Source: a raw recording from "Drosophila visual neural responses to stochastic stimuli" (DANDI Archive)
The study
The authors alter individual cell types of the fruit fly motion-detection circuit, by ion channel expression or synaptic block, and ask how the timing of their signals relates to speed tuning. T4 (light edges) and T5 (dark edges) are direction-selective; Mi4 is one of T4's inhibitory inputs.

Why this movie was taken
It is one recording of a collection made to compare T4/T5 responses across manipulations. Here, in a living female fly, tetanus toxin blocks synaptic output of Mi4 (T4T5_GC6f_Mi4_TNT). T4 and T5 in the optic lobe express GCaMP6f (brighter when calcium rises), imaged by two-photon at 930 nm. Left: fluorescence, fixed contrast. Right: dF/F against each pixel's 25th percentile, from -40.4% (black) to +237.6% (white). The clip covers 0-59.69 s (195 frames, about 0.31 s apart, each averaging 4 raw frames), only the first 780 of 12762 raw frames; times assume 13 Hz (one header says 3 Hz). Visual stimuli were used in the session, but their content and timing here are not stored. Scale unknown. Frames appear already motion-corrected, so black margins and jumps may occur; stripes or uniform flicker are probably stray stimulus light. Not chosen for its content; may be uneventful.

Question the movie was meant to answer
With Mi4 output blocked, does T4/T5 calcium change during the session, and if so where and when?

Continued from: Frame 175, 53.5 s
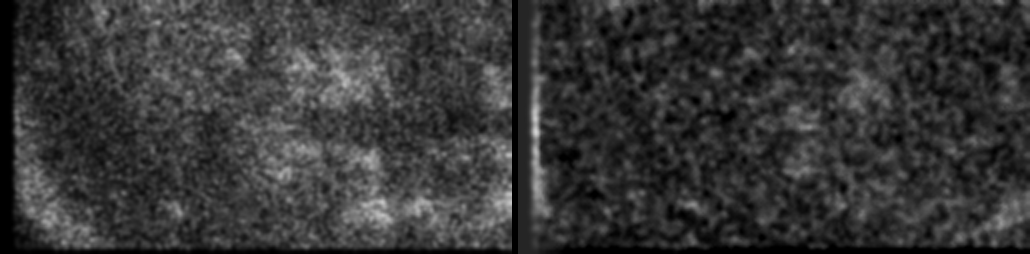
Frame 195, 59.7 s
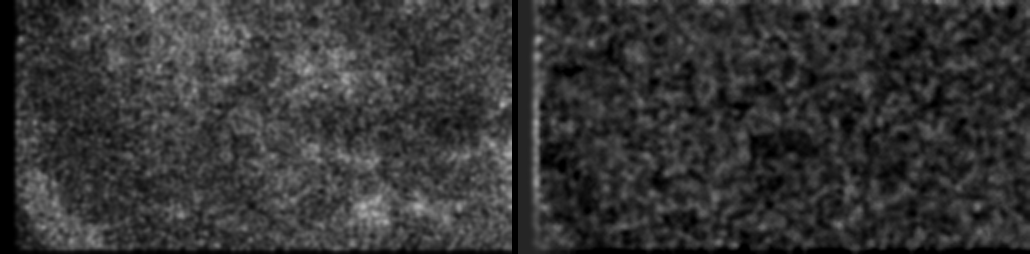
Several T4/T5 patches in the interior neuropil probably give a last modest calcium response before the population returns to rest. The faint patches I set aside at 52.9-53.5 s now look like its onset: from 53.8 to 54.5 s they are brighter at roughly the same sites, around two existing clumps, in raw fluorescence too. They weaken from 54.8 s, by 55.7 s only a weak trace remains in one, and by 56.6 s they are near baseline. Shared excitatory drive to several retinotopic sites is plausible. Quiet neuropil does not clearly sharpen or shift with them, so a depth change is the less likely cause. The far corner is raised at 53.5 and 55.4-55.7 s but not at 54.5 s, and it brightens when the tissue has shifted towards that edge, which fits movement better than firing.

From 57.5 to 59.7 s the map is nearly flat apart from a small shift of the tissue at 57.8 s, and the border band stays visible at baseline. The dark pockets at 59.7 s probably reflect drift.

Over this clip, T4/T5 calcium does change without Mi4 output, in local, transient bouts against long quiet. Stimulus timing and controls are needed to show what Mi4 block alters.

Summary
T4 and T5 compute local motion direction from light and dark edges. Mi4 normally supplies GABAergic inhibition to the base of the T4 dendrite, about 6% of T4's input synapses (PMC5435463), and tetanus toxin should block its release here. CT1 and C3, also GABAergic, still contact the same region. GCaMP6f reports the summed calcium of T4 and T5.

The population began near rest. From 0.3 to 2.2 s, neighbouring processes became active roughly in sequence along a band. The last cluster stayed bright until about 4.0 s, then recovered by about 5 s. An oblique strip gave a modest response at 6.5-7.4 s. After some seconds of quiet, one compact cluster within the band responded at 12.3-14.5, 15.7-17.8, 22.2-23.4 and 24.3-25.5 s, with a separate group joining at 22.2-23.7 s. A small elongated process responded at 31-32 s, together with a thin neurite, and again at 36.6-37.5 s. The border band brightened from about 43.5 s, peaked around 47 s and faded by 53.5 s. The end of the first band responded again at 47.4 s, and weaker interior responses probably followed at 48.6, 49.5, 50.5-51.1 and 53.8-54.5 s, before rest at 59.7 s. Some changes, such as the scattered rises at 28.0 s, were probably brain movement: the tissue moved repeatedly into one displaced arrangement.

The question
Partly answered. T4/T5 calcium does change with Mi4 output presumably blocked, in local bouts lasting from under a second to a few seconds. The clearest evidence is the bout at 0.3-4.3 s, the cluster at 12-26 s and the elongated process at 31-32 s, which rise and fall over successive frames while the resting anatomy largely holds. Events after 43 s are weaker because small drift cannot be excluded. No widespread firing appears, but a steady rise would be hidden in the baseline.

The movie cannot say which stimuli drove the responses, whether T4 or T5 responded, or what Mi4 block changed. Sparse local bouts of similar length also occur in one fly of the collection whose Mi4 was left intact but whose Tm3 was altered, so this pattern alone is not a sign of Mi4 block. An answer needs stimulus timing, separate labelling and unmanipulated control flies.

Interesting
1. Activity passed along neighbouring processes at 0.3-2.2 s. This could be an edge crossing retinotopic receptive fields, but the order was not strict. Confidence is moderate for the sequence, low for the cause. Test: align it to the stimulus log and reverse the edge direction.

2. One compact group responded at least four times between 12 and 26 s while most others stayed silent, and the elongated process at least twice between 31 and 38 s. They may have a favoured position or direction, or be unusually excitable. Confidence is high for recurrence, low for the reason. Test: map their receptive fields and tuning, and record in darkness, with and without Mi4 block.

3. The border band brightened over about four seconds and faded over about five, whereas clearer responses ended within about a second. It could be slowly changing drive, slow calcium clearance or neuropil drifting through focus; confidence that it is activity is low. Test: image volumes with a calcium-insensitive marker in T4/T5, comparing Mi4-blocked and control flies.

